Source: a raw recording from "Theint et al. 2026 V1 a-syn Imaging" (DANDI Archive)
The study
Lewy body dementias involve alpha-synuclein aggregates in cortical neurons and impaired visual perception. Thy1-jRGECO1a mice were injected in primary visual cortex (V1) with alpha-synuclein pre-formed fibrils, which seed aggregates, or a control solution, then imaged awake through a cranial window over the following months.

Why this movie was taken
It is one of many recordings made to compare spontaneous and visually evoked activity; it was not chosen for what it shows. The mouse is awake and head-fixed, 2 months after injection; the file does not say which injection it got. Left: jRGECO1a fluorescence in upper layers of V1, brighter when neurons and their processes fire; it does not report aggregates. Right: same field, rise above each pixel's 30th percentile (dF/F, black 0%, white +68%); faint flickering grain is photon noise. By protocol, gratings drifting in one of 8 directions appeared for 1 s, with 3 s of gray between; onsets and directions are not in the file. The clip covers 59.6 s of a longer recording: 150 frames, each averaging 4 raw frames taken at 10 Hz (0.4 s per frame). Pixels 1.1 µm. Frames were rigidly aligned and smoothed; motion in depth and bleaching are uncorrected.

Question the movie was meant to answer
Which neurons and processes in this field change brightness while gratings are shown, when, and how strongly?

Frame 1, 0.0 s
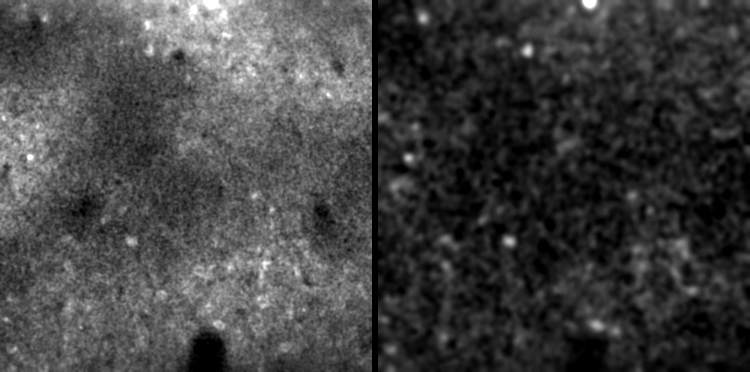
The upper layers of V1 start in a raised state: diffuse jRGECO1a sits about 9% above the clip's resting level, and a few scattered structures are active. Thy1 drives the sensor mainly in excitatory pyramidal neurons (PMC6181368). When these cells spike, calcium enters through voltage-gated channels and binds the sensor, which brightens quickly. In Thy1-jRGECO1a lines the signal then halves within about 110-180 ms in anesthetized V1 (PMC6181368), so each 0.4 s frame blends several spikes but carries little over to the next. Much of the diffuse fluorescence is probably neuropil, the intermingled dendrites and axons of many cells, and few clear cell bodies stand out from it. The dark gaps, including the sharp one at the field edge, are probably blood vessels, which lack sensor and absorb light.

In mouse V1, many such neurons prefer particular grating directions, so a drifting grating should recruit a subset of cells, while locomotion and arousal can shift the whole network. The experiment asks whether seeded alpha-synuclein aggregates alter this activity, but this animal's injection is unknown and the sensor cannot show aggregates.

Isolated compact spots rise furthest, strongest at the field edge, and are probably small somata or dendrites cut in cross-section. One frame cannot tell whether a grating is on or whether these spots are evoked or spontaneous.

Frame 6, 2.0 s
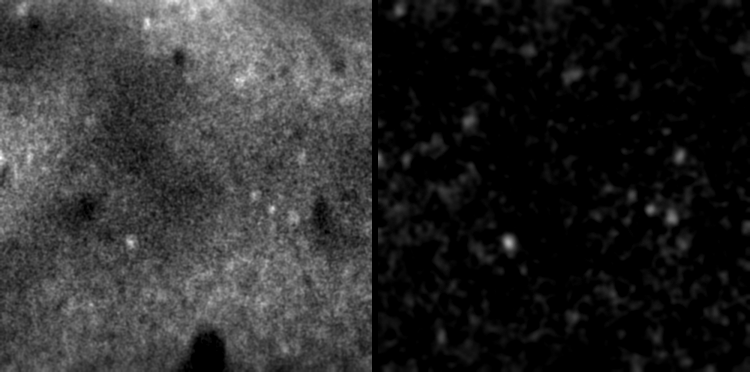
The raised V1 neuropil signal declines steadily over the first 1.2 s, then levels off, leaving the dF/F background darker. The shared dendritic and axonal activity is probably subsiding as calcium is pumped out and leaves jRGECO1a, perhaps after a grating or a brief arousal change. A very bright structure at the field edge follows the same course: it stays strong through 0.8 s, halves by 1.2 s and is gone by 1.6 s, as one cell or dendrite driven for about a second would behave. The pattern of vessels and resting puncta holds until about 1.2 s, so the fall itself is mostly calcium. The tissue does shift between 1.6 and 2.0 s, when fine puncta blur and vanish, so small changes at those times need caution.

One compact structure, probably a small soma or a dendrite in cross-section, dims by 0.4 s, then brightens again at 1.6 s and stays bright at 2.0 s, against the field-wide trend. That favors renewed firing, though refocusing remains possible. Three weaker spots beside the right-hand dark gap also stand out at 2.0 s.

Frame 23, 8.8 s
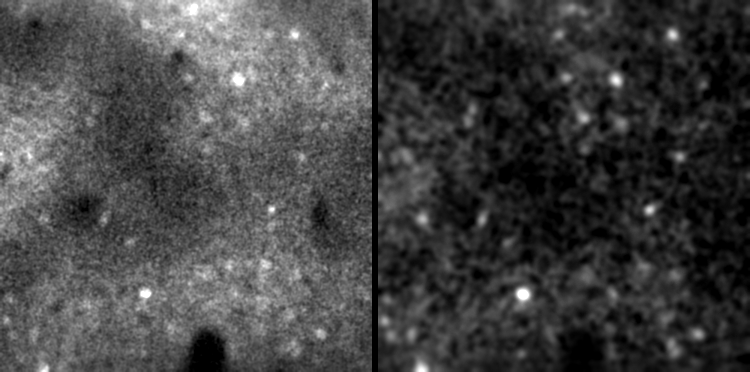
V1 goes through two bouts of shared activity separated by a quiet stretch. The soma or dendrite that brightened at 2.0 s dims by 3.2 s. Between 3.6 and 4.0 s jRGECO1a jumps by almost 10% across the whole neuropil, and by 4.4 s several compact structures are strong. The very bright field-edge structure returns at 4.4 to 4.8 s, for about as long as before. The signal falls below its resting level by 5.6 s, leaving few active spots. Diffuse signal climbs again by 7.6 s without standout cells, then jumps at 8.0 s. At 8.8 s about a dozen compact structures, probably small somata or dendrites, exceed a raised background, one very strongly. The rises are larger where resting fluorescence is higher, which argues against stray screen light.

The elevated moments at 0.0, 4.0 and 8.0 to 8.8 s fit the 4 s grating cycle, and the brightest structures differ between the last two, as expected if each direction recruits different neurons. Arousal could also produce such bouts. Depth movement remains a rival for individual spots at 8.0 to 8.8 s, when the whole pattern of puncta blurs and changes, so some new ones may have moved into focus.

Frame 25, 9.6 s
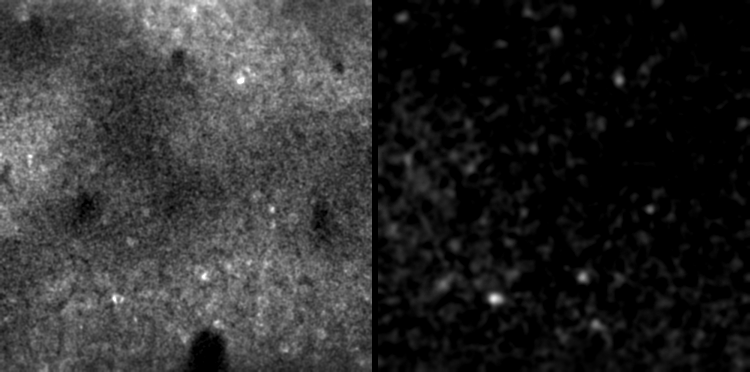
The shared activity in V1 neuropil ends abruptly. Most of the fall in diffuse jRGECO1a signal comes by 9.2 s, and only the side opposite the right-hand dark gap keeps a faint elevation at 9.6 s. Most of the dozen compact structures fade too, and the strongest is much weaker at 9.2 s and gone by 9.6 s. This would fit the end of a grating response or arousal bout: with a half-decay of 110-180 ms reported for this sensor in Thy1 mice (PMC6181368), most of the signal can be lost in one 0.4 s frame once firing stops. The tissue also settles back at 9.2 s from the displaced position it held at 8.0 to 8.8 s, so refocusing adds to the exchange of single spots.

A different structure nearby emerges weakly at 9.2 s, while the first is still visible, and becomes the brightest at 9.6 s, so the signal did not simply shift sideways. Another appears at 9.2 s and persists. These may be neurons firing late, after the shared bout.

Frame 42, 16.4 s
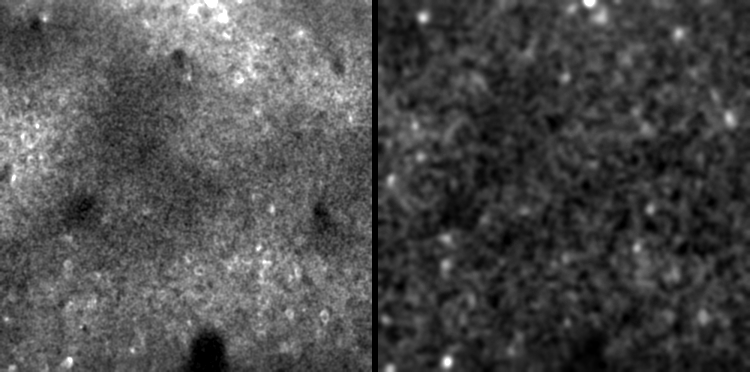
V1 alternates network-wide rises with sparse firing in single structures. The compact structure that emerged at 9.2 s is very bright at 10.0 s, dips at 10.4 s and is very bright again at 10.8 s while the neuropil is near baseline, and it is gone by 12.0 s. Two bursts of spikes between shared bouts explain this best, perhaps spontaneous or a response outlasting a grating.

Diffuse jRGECO1a jumps at 12.0 s and stays raised to 13.6 s. The field-edge structure flares again at 12.4 to 12.8 s, as it did in the two earlier clean bouts, and a soma beside the right-hand dark gap peaks at 12.8 s. Signal is low by 14.0 s, when another structure, already strongest at 13.6 s, stands out almost alone. At 16.4 s the neuropil reaches its highest level so far, about 13% above rest, with more than a dozen compact structures. These bouts fit the 4 s grating cycle. Most standout structures differ, as direction preference predicts, but the field-edge one is bright in both, so it is either broadly tuned or driven by something common to every bout.

Ring-shaped profiles now visible are probably somata with sensor-poor nuclei, so more cell bodies lie here than I first described. The vessels and resting puncta keep their pattern throughout, so these bouts are mostly calcium.

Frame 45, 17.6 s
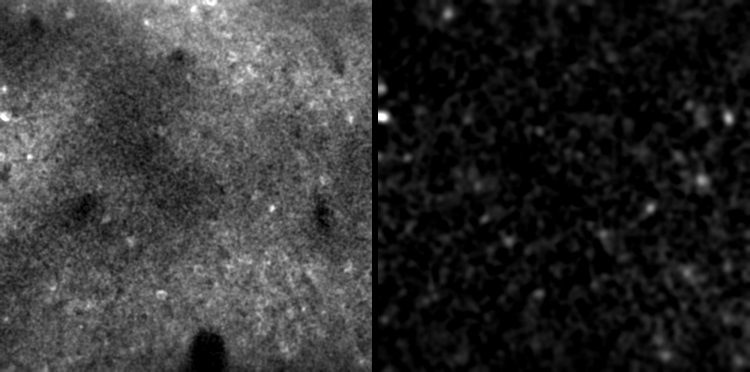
The shared V1 bout subsides, and this time the decline is spread over about 1.2 s: diffuse jRGECO1a signal is somewhat lower at 16.8 s, clearly lower at 17.2 s and near baseline at 17.6 s. This sensor halves in under 0.2 s in Thy1 mice (PMC6181368), so the slow decline means that neuropil firing itself tailed off rather than stopping at once. It cannot distinguish a grating ending from an arousal bout ending, though the field-edge structure again stays very bright through 16.8 s and weakens at 17.2 s.

Individual structures do not follow one time course. The small cluster in the lower field peaks at 16.8 s and is gone by 17.2 s, whereas the compact structure beside the right-hand dark gap stays elevated throughout, probably through continued spiking. Two structures at the left field edge run against the trend: one appears at 16.8 s and is dimming by 17.6 s, while its stronger neighbor appears at 17.2 s and persists. Another soma near the right edge peaks at 17.2 s, with a thin process, probably its dendrite, lit beside it. Vessels and resting puncta keep their arrangement, so these are best read as late-firing neurons.

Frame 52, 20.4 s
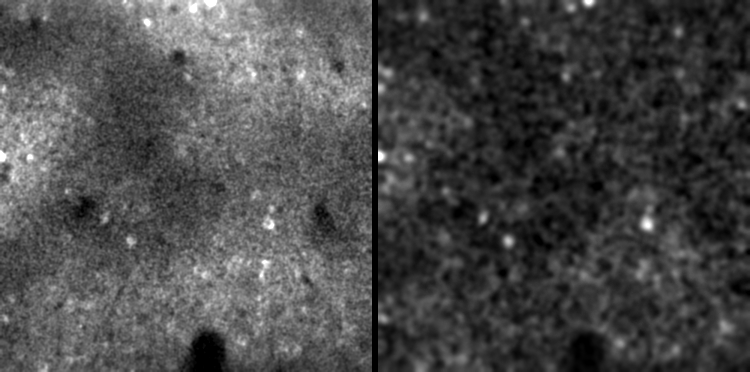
V1 stays quiet through 18.8 s, then enters another shared bout in which individual cells follow their own time courses. Diffuse jRGECO1a signal jumps at 19.2 s, slips slightly, and is up again at 20.4 s. A soma left of centre, the one that brightened at 1.6 to 2.4 s, rises at 19.2 s, peaks through 19.6 and 20.0 s, and dims by 20.4 s. Its faint profile was already visible at 17.6 s, so a burst of spikes explains this well.

A second soma, near the right-hand gap, is bright at 19.2 s, weak at 20.0 s and bright again at 20.4 s, now ring-shaped. The vessels and resting puncta do not change meanwhile, so it probably fired twice. Thin processes, probably dendrites, light up only at 19.2 s.

The field-edge structure flares at 20.0 to 20.4 s, on the same 4 s schedule as in earlier bouts, so the later part of this elevation is probably grating-driven. The neuropil and cells active at 19.2 s come too early for that schedule, which suggests spontaneous or arousal-linked firing running into the visual response.

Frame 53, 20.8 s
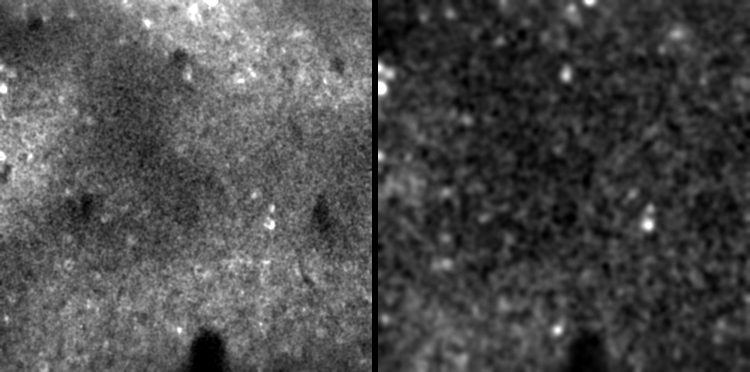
V1's shared activity holds at roughly its 20.4 s level, but the set of bright structures changes within one 0.4 s frame. Two neighboring compact structures in the lower-left field lose much of their excess jRGECO1a signal, while others brighten beside the large vessel, below the small upper vessel-like gap and, most strongly, at the left field edge. In Thy1 mice this sensor's signal halves in under 0.2 s (PMC6181368), so cells that stop firing can fade this fast and different neurons can take over within a continuing bout. The vessels and resting puncta keep the same pattern across the two frames, which makes tissue movement an unlikely explanation for the exchange.

The soma near the right-hand gap stays bright in both frames, with its smaller neighbor now clearer, and the top field-edge structure also persists. Continued spiking fits both, though one frame cannot tie either to a grating. Handover of this kind is expected if cells differ in response latency or prefer different phases of a drifting grating.

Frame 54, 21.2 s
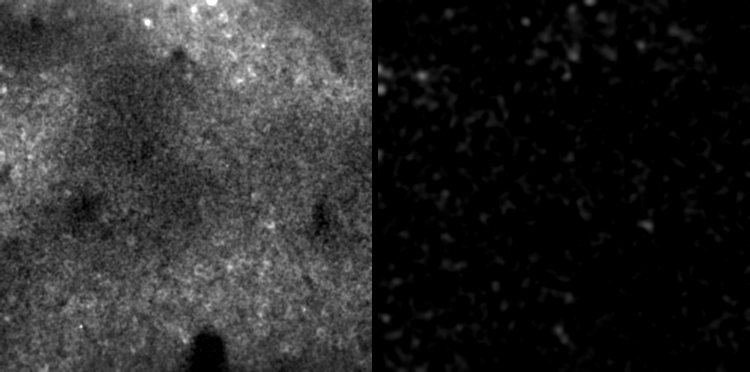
V1's shared elevation collapses within one 0.4 s frame. Neuropil jRGECO1a drops from about 12% above each pixel's 30th-percentile level to about 4% below it, by a similar amount in every part of the field. Only faint residual patches remain, mainly in the upper field and at the left edge. Firing across the dendritic and axonal network has probably stopped together. A collapse this fast is within the sensor's reach, because its signal halves in under 0.2 s in Thy1 mice (PMC6181368). It is sharper than the spread-out decline ending at 17.6 s, so the activity itself ended more abruptly here.

The soma near the right-hand gap loses its ring shape and most of its signal, its smaller neighbor fades, and the field-edge structure falls too. The vessels and resting puncta keep their pattern, so tissue movement explains little of this. The drop comes about 1.2 s after the field-edge structure switched on, as a 1 s grating response would, although the stimulus times are unknown. Falling below the resting level suggests that activity is briefly suppressed after the bout.

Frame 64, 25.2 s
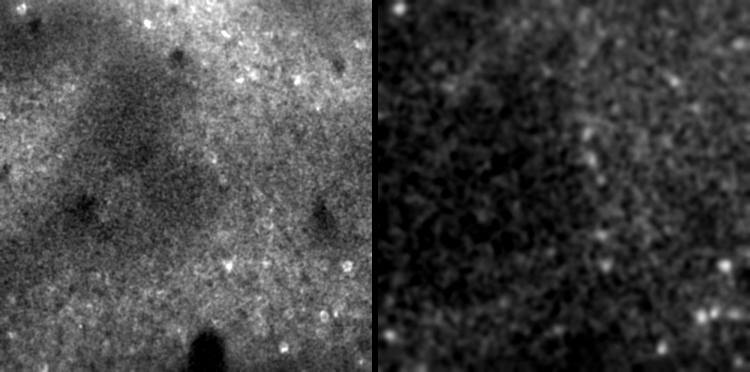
V1 passes through its deepest quiet phase so far, then recovers in steps toward another shared bout. At 22.0 and 22.4 s jRGECO1a lies about 10% below each pixel's 30th percentile almost everywhere, while the vessels and resting puncta stay in place. This is probably a real lull after the bout. Vessel dilation following activity could also dim the tissue by absorbing light, but nothing here measures it.

Diffuse signal returns weakly by 23.2 s, when two compact structures near the large vessel stand out; the brighter fades over the next 0.8 s, as if its firing were tapering. A small rise at 24.0 s gives way to a stronger one at 25.2 s, with the soma near the right-hand gap bright at 24.8 s. At 25.2 s the neuropil gains about 15% around the upper right but only about 4% in the shaded left-central region, so the rise is regional. About a dozen structures stand out, including a ring-shaped soma and a cluster in the lower right. The timing fits the 4 s cycle, though this bout develops late and the field-edge structure that marked earlier ones barely responds. A different grating direction would explain that.

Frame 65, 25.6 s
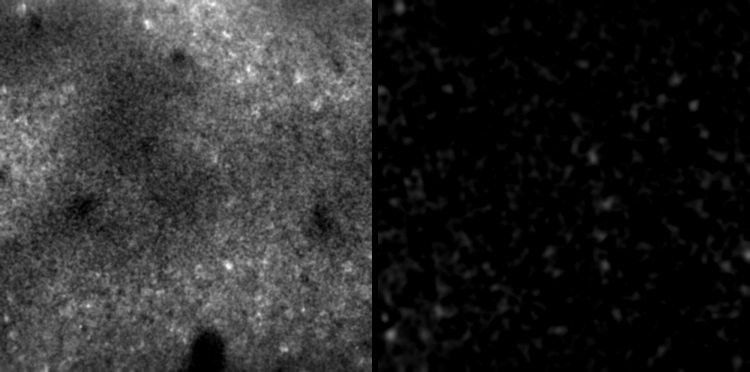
V1's shared elevation ends almost at once. Diffuse jRGECO1a falls to or below each pixel's 30th percentile across most of the field, with faint scattered patches left. The regional rise toward the right-hand gap is lost completely. As at 21.2 s, firing has probably stopped together across the network and the fast sensor follows within one 0.4 s frame. The ring-shaped somata in the lower right lose their outlines with it, as expected when cytoplasmic calcium drops, while the vessels and resting puncta stay in place.

The lower-right cluster loses nearly all its excess signal. A spot at the lower-left edge and a few in the right half remain weakly above baseline, perhaps from lingering calcium or a last few spikes. A compact structure above the large vessel stays bright in fluorescence yet shows little dF/F, so its brightness is mostly resting signal; jRGECO1a is known to collect in lysosomes as bright puncta that respond less (PMC4846379). If it is the one that stayed bright from 24.0 to 25.2 s, sustained firing is not needed to explain it.

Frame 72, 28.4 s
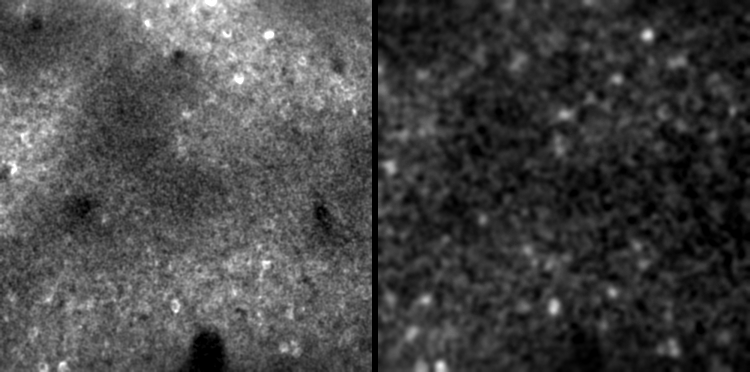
V1 repeats its pattern of deep quiet followed by a shared bout, with the neuropil rising in two steps. Diffuse jRGECO1a stays at or below each pixel's 30th percentile almost everywhere at 26.0 and 26.4 s, returns abruptly at 26.8 s, sags through 27.6 s, then climbs through 28.0 to 28.4 s. The second step again fits the 4 s cycle, so a grating response is plausible; the weaker 26.8 s step falls between cycles and may be a rebound from the trough or spontaneous activity.

Single structures follow their own courses. One in the centre of the field and one at the lower right stand out at 28.0 s but fade by 28.4 s as the neuropil still rises, whereas one at the lower-left edge persists. That one also fired at 12.4 s, four cycles earlier, so it may prefer one grating orientation. About a dozen are bright at 28.4 s, including a ring-shaped soma beside the large vessel. Many ring-shaped somata emerge together without any change in vessels or resting puncta that would mark movement, so they probably stand out because calcium fills their cytoplasm around a sensor-poor nucleus.

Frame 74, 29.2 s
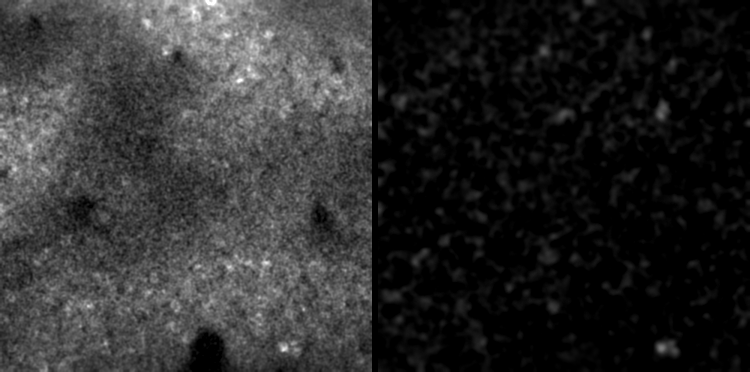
V1's shared bout ends in two stages. Neuropil jRGECO1a falls modestly by 28.8 s, then back to about each pixel's 30th percentile at 29.2 s. Both stages suit subsiding firing: with this sensor's fast decay in Thy1 mice (PMC6181368), the second steep drop needs no tissue movement, and the vessels and resting puncta hold their pattern. Steep falls at 21.2, 25.6 and 29.2 s are about 4 s apart, as responses to gratings repeating every 4 s would be, each ending roughly 1.2 s after its cycle begins.

Single cells differ. The ring-shaped soma beside the large vessel dims by 28.8 s, as does the lower-left edge structure, so both fired mainly early in the response. A soma in the upper centre, another to its right and the lower-right cluster brighten at 28.8 s. The cluster still keeps its place and much of its excess at 29.2 s, probably reflecting late firing. Such spread in timing within one bout points to cells with different latencies or stimulus phases rather than a single common signal.

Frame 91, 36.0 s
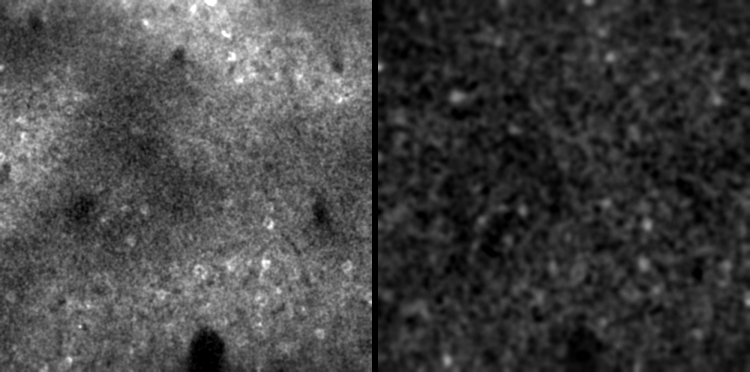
V1 drops into another deep trough, then passes through a weak bout before a sharp one. At 30.4 s jRGECO1a is at or below each pixel's 30th percentile almost everywhere, and the lower-right cluster has faded, as expected for lingering calcium. Diffuse signal returns at 30.8 to 31.2 s, dips, and rises again at 32.0 s, when the field-edge structure of earlier bouts flares and stays bright to 32.8 s. The neuropil response is small this time, but it arrives on the 4 s schedule; this network may simply respond less to that grating or in that arousal state. A low plateau follows through 35.6 s, and at 36.0 s the neuropil jumps in one frame to about 9% above rest.

Single cells fire on their own schedules. One in the lower-right field lights strongly at 32.8 s with a faint adjoining process, probably its dendrite, is lost by 33.6 s and returns more weakly at 36.0 s in the same place. The soma left of centre that fired at 19.2 to 20.4 s brightens at 33.6 s, is strongest at 34.0 s and remains raised to 34.8 s, between bouts, favoring real activity independent of the grating. Many ring-shaped somata stand out at 36.0 s without a shift in vessels or puncta, so that peak is mostly calcium.

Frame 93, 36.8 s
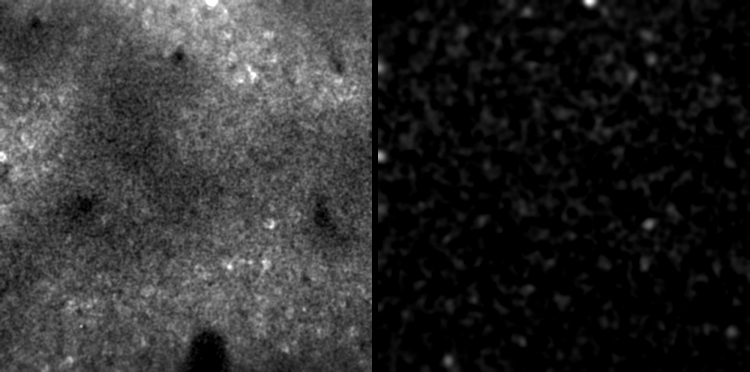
V1's shared elevation ends abruptly again: neuropil jRGECO1a loses most of its excess by 36.4 s and is near each pixel's 30th percentile across most of the field at 36.8 s, with slightly more residual signal in the upper field. Vessels and resting puncta do not change, so calcium in the dendrites and axons has dropped as shared firing stopped.

The field does not fall silent together. The top field-edge structure, only moderately raised at 36.0 s, is very bright at 36.4 and 36.8 s, about 0.4 s behind the neuropil, as it was in the bouts at 4.4 and 12.4 s. It probably belongs to a cell or dendrite driven by the same gratings with a longer or later response. A structure at the left edge brightens with it and persists, and one at the lower-left edge peaks only at 36.4 s, a brief response. A soma left of the right-hand gap dims at 36.4 s and is ring-shaped again at 36.8 s, consistent with a few new spikes. A neighbor below it stays elevated through 36.4 s and then fades, as expected for lingering calcium.

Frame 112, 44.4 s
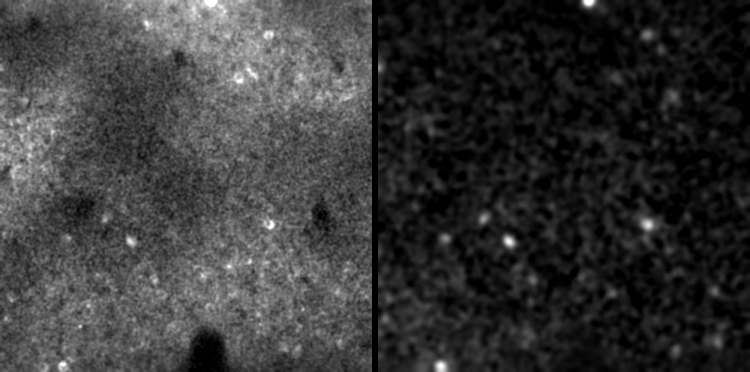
V1 neuropil runs through two more shared rises, peaking near 40.0 and 44.0 s, the second clearly stronger, separated by a trough at 42.0 s that leaves jRGECO1a below the 30th percentile almost everywhere. Peaks this regular through the recording make grating-driven responses the likeliest cause. A row of small puncta in the lower field is recognizable at 38.0, 42.0 and 43.2 s, so these swings are largely calcium.

Single cells follow other schedules, some of which repeat. A soma in the upper right brightens at 40.4 s and flares at 40.8 s while the neuropil is already falling; it was also bright at 8.8 s, eight cycles earlier. Its ring is still visible at 44.4 s with little excess signal, favoring a real burst of spikes. The lower-left edge structure is strong at 44.4 s, after 12.4 and 28.0 s, four cycles apart. If the eight directions recur in a fixed order, four cycles could bring the same orientation and eight the same direction, as tuned cells would show. At 44.4 s the soma left of the right-hand gap and the top field-edge structure are bright again, also as at 12.8 s. The soma left of centre and its neighbor join them from 44.0 s, probably a small group firing together. A central structure is active at both 39.2 and 43.2 s, just before each peak.

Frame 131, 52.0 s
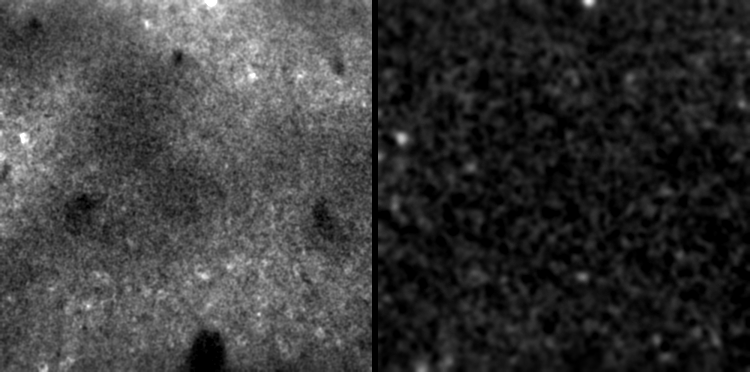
V1 repeats its cycle of trough and shared rise, and this time the rise is carried mainly by neuropil. By 45.6 s jRGECO1a is at or below the 30th percentile almost everywhere; only the soma left of the right-hand gap keeps a weak excess in the same place, consistent with lingering calcium. Diffuse signal climbs to a peak near 48.0 s with few standout cells, suggesting summed weak activity in many dendrites and axons. In other mice, V1 neuropil also responds to gratings more reliably than neighboring somata do (PMC5519560). The row of lower-field puncta is visible in both trough and peak, so this swing is mostly calcium. Signal then falls steeply at 48.4 s, and a weaker rise at 52.0 s again fits the 4 s cycle.

The top field-edge structure follows the same cycle, bright at 48.4 to 49.2 s, shortly after the neuropil, and again at 52.0 s. A pair of weaker structures active around 48.4 to 48.8 s also responded at 16.4 and 32.0 to 32.8 s, every fourth cycle, as cells preferring one orientation might. Other structures fire out of step: one above the right-hand gap is bright at 49.6 s and dimmer at 50.8 s, as if its calcium were clearing. Another, left of the gap, brightens at 46.8 and 50.8 s, between neuropil peaks.

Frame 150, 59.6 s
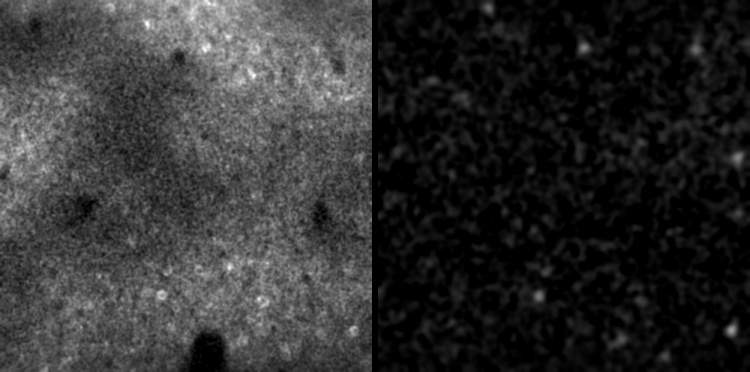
V1 produces its largest recruitment of the clip, then contracts to a local remnant. The 52.0 s rise peaks across the field at 52.8 s with about 30 bright structures, including the top field-edge one, and almost vanishes at 53.2 s. A second field-wide surge follows at 53.6 to 54.0 s, with nearly 40. It falls between grating cycles, so it is probably spontaneous or arousal-linked. By 54.4 s the upper right has gone dark while neuropil and several structures stay raised in the lower-left region, where the signal drains away by 55.6 s. Activity therefore withdrew into that region rather than starting there, perhaps because a local group kept firing. A smaller field-wide rise at 56.0 s is again on the 4 s cycle.

One soma left of centre stays very bright from 54.0 to 56.4 s and has lost its excess by 57.2 s with a faint profile remaining, which favors sustained firing. This soma and several others were also active in the early, off-cycle part of the bout at 19.2 to 20.4 s, so part of the same ensemble seems to have re-formed.

The neuropil is lowest at 57.6 s, just when a lower-field structure flares alone; it is back near rest by 58.4 s. Weak neuropil signal returns near 58.8 s, and scattered structures at 59.6 s include a ring-shaped soma already visible at 58.4 s.

